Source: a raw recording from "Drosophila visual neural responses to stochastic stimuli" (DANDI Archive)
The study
The authors alter ion channel expression in single cell types of the fly motion-detection circuit and ask how the timing of excitatory and inhibitory inputs sets the speed tuning of motion detection. Tm3 is a medulla neuron that excites T4, the direction-selective cell for light edges.

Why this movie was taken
It is one of many recordings of Tm3 in control and manipulated flies, collected to measure responses to visual stimuli; it was not chosen for what it shows. A living female Drosophila carries RNAi against the calcium channel cacophony in Tm3. Tm3 neurons in the optic lobe express the voltage indicator ArcLight, which dims slightly on depolarisation. Two-photon imaging (930 nm), one grey fluorescence panel. The clip is raw frames 3459-4238 of 8498, four averaged per frame (about 0.31 s each), 0 to 59.69 s, using the stated 13 Hz (a series header says 3 Hz, taken to be an error). What was shown to the fly during the clip is not stored. No scale; orientation may be rotated or mirrored. Frames appear already motion-corrected, so jumps or black margins are possible; smoothed by 1 px, fixed contrast, no bleaching correction. Voltage signals may be too small to see; horizontal stripes or uniform flicker are probably stray stimulus light.

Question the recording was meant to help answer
How does the membrane voltage of Tm3 follow visual stimuli over time when cacophony is targeted, compared with control flies?

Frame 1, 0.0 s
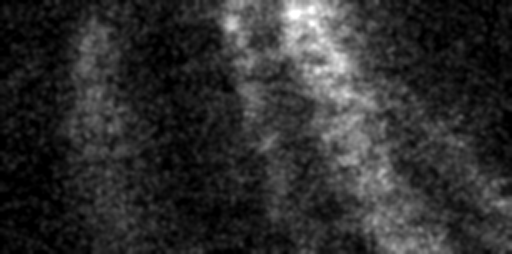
Tm3 neurons bring light-increment signals into the fly's motion pathway. From other work, each cell takes input in the outer medulla, largely from the lamina cell L1, sends a neurite through the deeper layers, and contacts T4 dendrites in layer M10, where it is probably cholinergic [PMC5435463], before its axon continues through the second optic chiasm to the lobula [PMC6797552]. Many Tm3 cells side by side, each branching at the same depths, build the layers seen here: one dense, broad band of ArcLight-labelled processes, a thinner, beaded one beside it, and a faint, wide band farther out on the thinner layer's side. These are probably arbor layers, but I cannot name them without orientation. The faint band on the far side of the dense layer slants away from it instead of running parallel, so it may be a bundle of Tm3 axons or cell-body fibres, not another arbor layer. The patchy texture fits packed neurites and terminals, although photon noise contributes.

In recordings by others, Tm3's membrane potential rises with luminance [PMC8891015]. Cacophony, a voltage-gated calcium channel best known for driving transmitter release [PMC7655108], could also shape the height and duration of these depolarisations, so knocking it down tests whether Tm3's own channels set the timing of excitation reaching T4.

ArcLight sits in the membrane and dims when Tm3 depolarises, but one frame gives no resting level. Band brightness here reflects membrane density and expression as well as voltage, so whether Tm3 is resting or responding is still unknown. Each frame pools about 0.31 s, which will blur fast transients.

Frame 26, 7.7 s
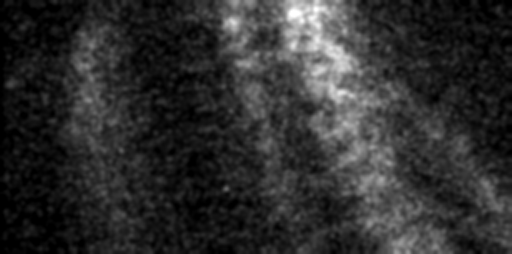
ArcLight in Tm3 dims slightly over this interval: averaged over the whole dense layer, fluorescence falls by about 4% between 1 and 4 s, stays low to about 7 s and is recovering by 7.7 s, with smaller parallel changes in the other layers. Dimming is the direction expected for depolarisation, but one slow dip with no stimulus record could also be a change in excitation light, focus or pH, so it cannot yet be called a voltage response. On top of it, all layers flicker together by 2 to 3% from frame to frame. That is more than photon noise should give when a whole layer is averaged, so it is a shared signal of unknown origin, neural or instrumental. Neighbouring Tm3 cells view different points in space, so their individual responses could still cancel across a layer.

The frames also refine the reading of the texture. The brightest clumps in the dense layer, and the bright bead in the thinner one, recur at the same sites, so they are probably real clusters of labelled Tm3 processes. Most of the finer grain between them reshuffles from frame to frame, as photon noise would make it, and should not be read as single neurites becoming active.

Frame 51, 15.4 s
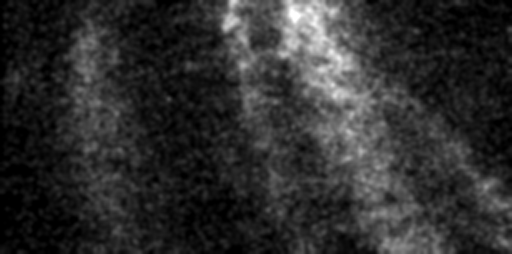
Tm3's ArcLight signal rises and then falls in every band: the dense layer brightens by about 4% to a maximum near 9 to 10 s, then dims by about 7% to a minimum near 15 s. If this is voltage, the population was relatively hyperpolarised at the maximum and depolarised at the minimum. The unlabelled tissue does not show the swing, so added stray stimulus light is unlikely to be the source, but excitation power, focus or pH could still contribute. The swing lasts seconds, longer than the rapid changes expected from Tm3 following single light steps, so a slow drive or a non-neural cause is plausible. The bead in the thinner layer stands out most at 11.7 s and is more drawn out by 15.4 s. A change at one spot in one frame is more simply explained by photon noise than by local hyperpolarisation.

What holds steady is the anatomy. A rounded unlabelled gap persists between the thinner and dense layers, with a faint labelled strand repeatedly visible along one edge, joining the two. The strand is probably Tm3 neurites passing from one arbor layer to the next; the gap could hold other neurons' processes, glia or a trachea. Any effect of cacophony knockdown would have to come from responses averaged over many stimulus events and compared with control flies.

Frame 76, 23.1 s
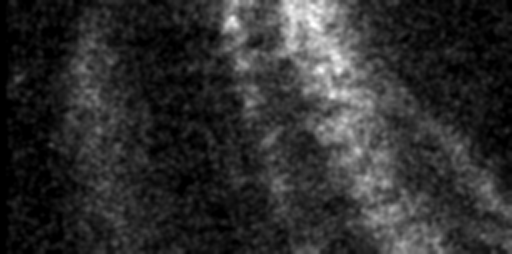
Tm3's ArcLight signal recovers from its low at 15 s: the dense and thinner layers brighten by about 5% by 19 to 20 s, then change little to 23.1 s. This upswing is smaller and less sharply peaked than the one near 9 to 10 s, but it follows it by about 10 s and again involves every band. That hints at a repeating slow modulation, either of Tm3 membrane voltage or of the recording conditions.

At 23.1 s a narrow blank margin shows that motion correction shifted the image slightly sideways. In the same frame the thinner layer looks more broken into beads, a short oblique process appears beside it, and the unlabelled gap narrows. The shift is small and the layers are about as sharp as in other frames, so a change of depth is not established; photon noise in one frame explains these differences as well.

A strand crossing the dense layer obliquely recurs near the same place in most frames, pointing toward the fainter neighbouring band, so it is probably a Tm3 neurite or bundle. The beads may be varicosities or branches of neighbouring Tm3 cells, but one frame cannot show this.

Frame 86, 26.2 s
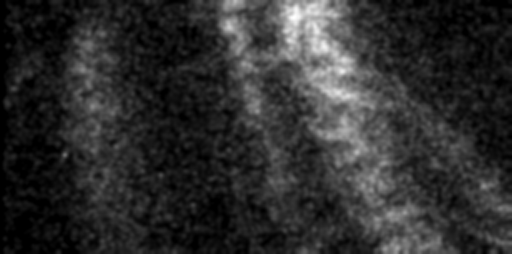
ArcLight dims across the Tm3 layers here: the dense and thinner layers fall by about 5 to 6% from 23 s to a low near 25 s and have recovered part of the way by 26.2 s. The fall lasts over a second and includes the band beyond the dense layer, so it is not a single-frame fluctuation. It comes about 10 s after the low at 15 s, which strengthens the case for a slow repeating modulation. Depolarisation of the population would dim ArcLight in this way, but no stimulus record ties the timing to vision. The bright point on the oblique strand at 23.7 s is gone by the next frame, so it gives no evidence of a local hyperpolarisation.

The beading and the short oblique process seen at 23.1 s do not last. The process is no longer distinct by 23.7 s, and by 26.2 s the thinner layer looks more continuous and the unlabelled gap is clear again. Photon noise could explain this, as could a brief tissue shift, so I would not treat that process as an established Tm3 branch.

The strand crossing the dense layer and the faint bridge to the thinner layer do recur, which strengthens the case that they are Tm3 neurites. The effect of cacophony knockdown on response timing remains untested.

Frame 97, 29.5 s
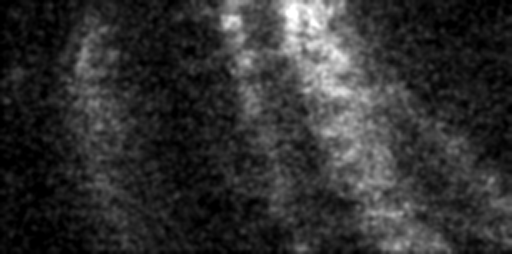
The Tm3 layers brighten together in this interval: the dense and thinner layers each gain about 7% between 26.2 and 29.5 s, and the outer faint band rises with them. In ArcLight this would mean repolarisation or hyperpolarisation after the dimmer phase at 25 s. The rise arrives about 10 s after the previous maximum, so the slow modulation now looks rhythmic. Excitation light or slow brain movement could have the same period, and nothing in the frames reports which is acting. In the last two frames the bridge between the thinner and dense layers is harder to follow, although the layers it joins are brighter, which is most simply photon noise.

The thinner layer looks beaded again at 27.4 s, and its bright bead keeps nearly the same place through 29.5 s. This makes the beading more likely to be real Tm3 anatomy, probably varicosities or side branches of neighbouring cells, seen more or less clearly from frame to frame. It does not show release or activity at those sites, so the effect of cacophony knockdown remains untested.

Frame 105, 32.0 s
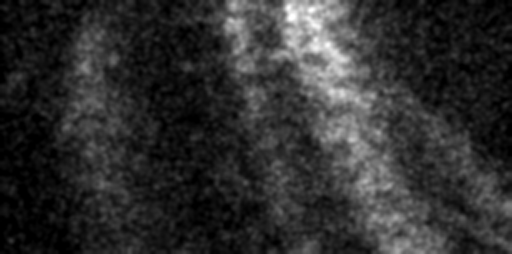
The brightening of the Tm3 layers reaches its maximum near 30 s and then reverses: by 32.0 s the layers have dimmed by about 4% overall, most in the thinner one. The turn is shared by the bands, as expected if the Tm3 population were slowly depolarising again, but equally if imaging conditions were changing for all of them. The oblique strand crossing the dense layer stands out at 30.5 s, but it is present throughout and its prominence changes from one frame to the next, so this is not good evidence of local hyperpolarisation.

The bridge between the thinner and dense layers, hard to follow at 29.5 s, is clear again from 31.1 s and closes off one end of the unlabelled gap. Its return fits a low photon count better than a lasting change in those Tm3 processes. A smaller dark pocket inside the dense layer, just beside the strand, recurs in most frames, so it is probably a real space among the Tm3 arbors, perhaps filled by unlabelled neurites or glia. The effect of cacophony knockdown on response timing remains untested.

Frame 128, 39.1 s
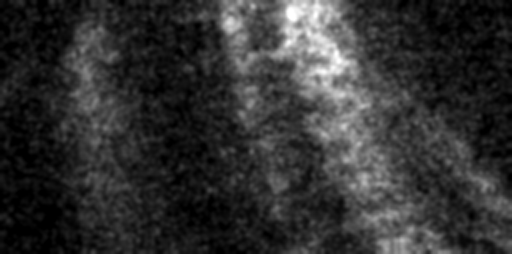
Tm3's ArcLight signal makes its clearest swing so far: every band dims to a low between 33 and 35 s, then brightens to 39.1 s, by about 10% in the dense layer and 15% in the thinner one. The low follows the one at 25 s by nearly 10 s, keeping the rhythm. As voltage this would be a population depolarisation followed by repolarisation, and a repeating visual stimulus could drive it, but the clip stores none. Slow brain movement, excitation light and the indicator's pH sensitivity [PMC4603945] remain alternatives. The bead in the thinner layer stands out at 36.6 and 37.8 s and softens by 39.1 s while the layer as a whole brightens, so its changes do not follow the swing and fit photon noise.

The oblique strand in the dense layer is distinct from 35.7 to 37.8 s but hard to follow at 39.1 s, while neighbouring clumps stay bright. It is one frame, and photon noise is enough to explain it. The bridge to the thinner layer stays traceable, strengthening its reading as Tm3 neurites. The effect of cacophony knockdown remains untested.

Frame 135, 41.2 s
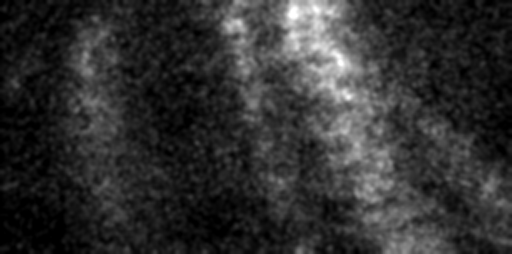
The Tm3 layers reach their brightest here, between 39.4 and 40.6 s, and are already dimming by 41.2 s, when the dense layer is about 6% below its level around 40 s. This maximum follows the one near 30 s by 10 s and is larger. The dimming at 41.2 s is therefore part of a turn seen in the dense, thinner and outer faint layers together. ArcLight would dim like this if Tm3 depolarised, but the shared timing does not by itself separate voltage from a change in the imaging.

The oblique strand in the dense layer, hard to follow at 39.1 s, is distinct again at 39.4 s and at 40.9 s, then shrinks to little more than a bright point at 41.2 s. Its quick return at the same place supports a fixed Tm3 neurite or bundle seen more or less clearly as photon count varies. The bridge to the thinner layer is traceable to 40.9 s, then weakens at 41.2 s, so its visibility should not be read as activity. The effect of cacophony knockdown remains untested.

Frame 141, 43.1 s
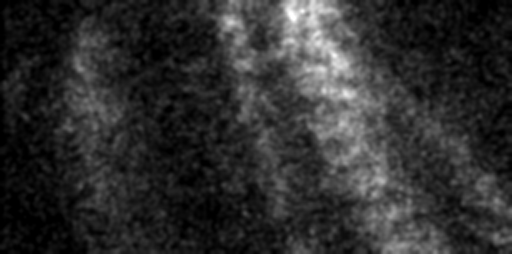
The Tm3 layers hold an intermediate ArcLight level between 41.2 and 43.1 s, clearly below the maximum at 40 s, with frame-to-frame swings and a lower value in the last frame. The fall that began just before 41.2 s has therefore slowed. If it is voltage, the population remains less hyperpolarised than at 40 s, but two seconds cannot show where the cycle turns.

The oblique strand, reduced to little more than a bright point at 41.2 s, is drawn out again by 41.5 s and stays traceable, though its length and brightest spot vary. At 41.5 and 42.5 s it reaches the far edge of the dense layer, toward the fainter neighbouring band. This supports Tm3 neurites leaving the dense layer there, although a continuous path into that band is not resolved. The bridge to the thinner layer is strongest at 41.5 s and weaker by 43.1 s, without a matching change in the layers it joins, so photon count explains it better than voltage. The effect of cacophony knockdown remains untested.

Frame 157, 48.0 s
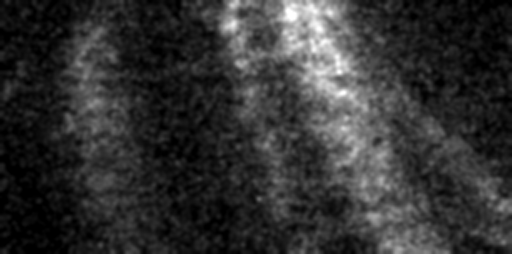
The Tm3 layers dim sharply and then brighten: at 45.2 s the dense layer drops by about 12% from 44.6 s, the thinner, outer and far bands drop with it, and all climb to a high level by 48.0 s. The lower brightness at 45.5 s is the recovery from this drop. The low comes about 10 s after the one near 35 s, so the rhythm persists, and a drop in every band at once is more than photon noise. It could be a brief population depolarisation or an imaging change; a sharp fall within about half a second is compatible with either.

The oblique strand stays at the same site throughout, soft at 45.5 s and clearer at 46.5 s, where it tapers toward the far edge of the dense layer. The bridge to the thinner layer is clearest at 44.6 s and traceable again at 48.0 s. Their contrast against the surrounding tissue does not follow the brightness of the layers, so both still read best as fixed Tm3 neurites seen with varying clarity. The small unlabelled pocket beside the strand also recurs, supporting a real space among the arbors. The effect of cacophony knockdown remains untested.

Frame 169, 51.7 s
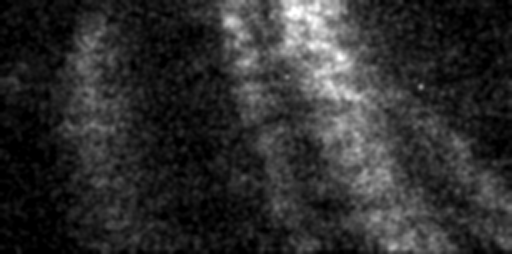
Tm3's ArcLight signal stays high from 48.0 to about 50 s and then dims by about 5% to 51.7 s, in all layers. This maximum follows the one at 40 s by a little under 10 s, so the slow modulation continues; as voltage, the population would be depolarising again toward 51.7 s. The oblique strand in the dense layer is longest and most distinct at 49.2 s, softens by 51.1 s and is drawn out again at 51.7 s, always at the same site. This fits a fixed Tm3 neurite or bundle better than a local hyperpolarisation.

The bridge to the thinner layer is traceable through 51.1 s, then largely lost at 51.7 s. In that same frame the thinner layer separates into patches and the unlabelled gap loses its clear outline, much as at 23.1 s. The frame was realigned only slightly, and the strand is still distinct in it, so photon noise is a sufficient explanation and a change of depth remains a possibility only. The effect of cacophony knockdown remains untested.

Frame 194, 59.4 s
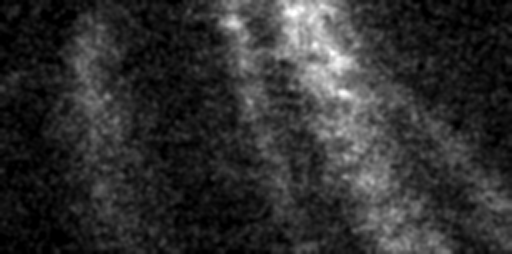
Tm3's ArcLight signal goes through one more, weaker low: the dense layer dims by about 4% from 52 s to around 55.7 s, and recovers by 59.4 s. The band beyond the dense layer dims too, but the thinner layer changes less and the outer faint band hardly at all. Uneven depth like this is not what a uniform change in excitation light would give, and fits better with processes behaving differently from place to place, though slow movement in depth could also do it. The unlabelled gap regains its outline by 52.9 s, and the bridge bordering it is traceable again, then sharp at 55.4 s, so its loss at 51.7 s was not a lasting change in those Tm3 processes.

The oblique strand is drawn out at 54.2 and 55.4 s, then shortens to a bright point by 59.4 s, much as at 41.2 s, so this is not good evidence of local hyperpolarisation. A bright spot in the faint band beyond the dense layer at 58.2 s is gone by 59.4 s.

The low arrives about 10 s after the one at 45 s. Testing cacophony knockdown still needs responses aligned to known stimuli, averaged and compared with control flies.

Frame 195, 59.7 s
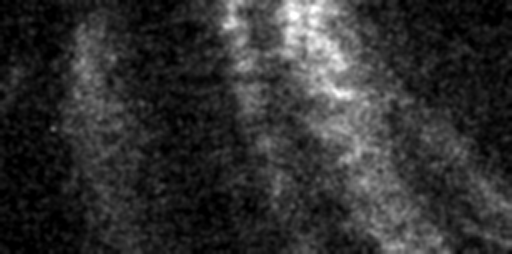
Tm3 ends the clip in a rising phase of its slow ArcLight modulation. In this last 0.3 s step the thinner and outer layers brighten by about 3 to 5% and the dense layer hardly changes, within the usual frame-to-frame variation. The oblique strand, only a bright point at 59.4 s, is drawn out again at the same site. Recovery within one frame supports a fixed Tm3 neurite or bundle seen with varying clarity, not a local hyperpolarisation that would brighten ArcLight.

The clip therefore shows stable layered Tm3 anatomy over a minute, with the brightness of the layers rising and falling about every 10 s by around 3% either side of its average, and by up to 8% near 40 s. The swing is stronger and about 1 s earlier toward the brighter end of the dense layer, while position, sharpness and unlabelled tissue show no clear swing with it. That makes stray light and simple sideways movement unlikely and leaves population voltage, pH, depth movement and excitation light as candidates. Any effect of cacophony knockdown remains untested without stimulus timing and control flies.

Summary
Tm3 neurons carry light-increment signals from the outer medulla to T4 dendrites. From other work, their membrane potential follows luminance [PMC8891015], they are probably cholinergic [PMC5435463], and cacophony drives calcium entry at presynaptic sites [PMC7655108]. Here Tm3 arbors form a dense layer, a thinner beaded layer beside it and a faint, wide layer farther out; a band of fine fibres slanting away on the other side is probably axons or cell-body fibres. This arrangement held from 0 to 59.7 s. The brightness of the layers did not hold still: it rose and fell about every 10 s, with highs near 9.5, 19.5, 30, 40 and 49.5 s and lows near 15, 25, 34.5, 45 and 55.5 s. The swing averaged about 3% either side of the mean, was weak near 20 s and largest between 34.5 and 40 s. Fine processes varied in clarity from frame to frame without following this cycle: an oblique strand in the dense layer shrank to a point at 41.2 and 59.4 s and was drawn out again one frame later, and a bridge to the thinner layer faded and returned. Photon noise explains those changes best. Small sideways realignments, as at 23.1 s, show that the brain moved a little.

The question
This movie does not answer the question. It contains a slow ArcLight modulation that could be Tm3 voltage, with the lows as depolarisation, but nothing ties it to a stimulus. Unlabelled tissue does not swing, so added stray light is unlikely. The swing is stronger (about 4% against 2.7%) and about 1 s earlier at the brighter end of the dense layer than at the other, so a uniform change in excitation light cannot be the whole cause. Sideways position and sharpness do not follow it, which argues against movement without excluding a change in depth. ArcLight is also pH-sensitive [PMC4603945]. A faster flicker of 2 to 3%, shared by all layers, exceeds photon noise and is unexplained too. In the five other flies compared, one with the same knockdown and one with slowpoke knockdown cycled near 10 s; a third cacophony-knockdown fly and two controls showed no clear cycle, but the controls drifted more and may have been shown something else. The clip therefore supports neither a changed nor an unchanged response. It would take stimulus-aligned averages at full frame rate, for each cell or column, compared with controls, and a measure of knockdown strength.

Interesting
1. The 10 s cycle (low near 34.5 s, high near 40 s) repeats through the minute. I am confident that it is in the fluorescence and unsure whether it is voltage. Stimulus times would test a visual drive; a voltage-insensitive membrane marker imaged at the same time would separate voltage from movement and light.

2. Beads in the thinner layer, a bridge (39.1 s) and an oblique strand (59.7 s) recur at fixed sites. I am confident that they are anatomical, and less sure what they are: varicosities, branches of neighbouring cells, or neurites linking layers. Single-cell labelling with a presynaptic marker would tell.

3. The dense layer is about twice as bright at one end as at the other throughout, and the cycle is stronger there. This could reflect denser arbors, uneven expression or an oblique section. Imaging at several depths with a second membrane marker would separate these. If expression varies, knockdown might too, which cacophony staining could check.

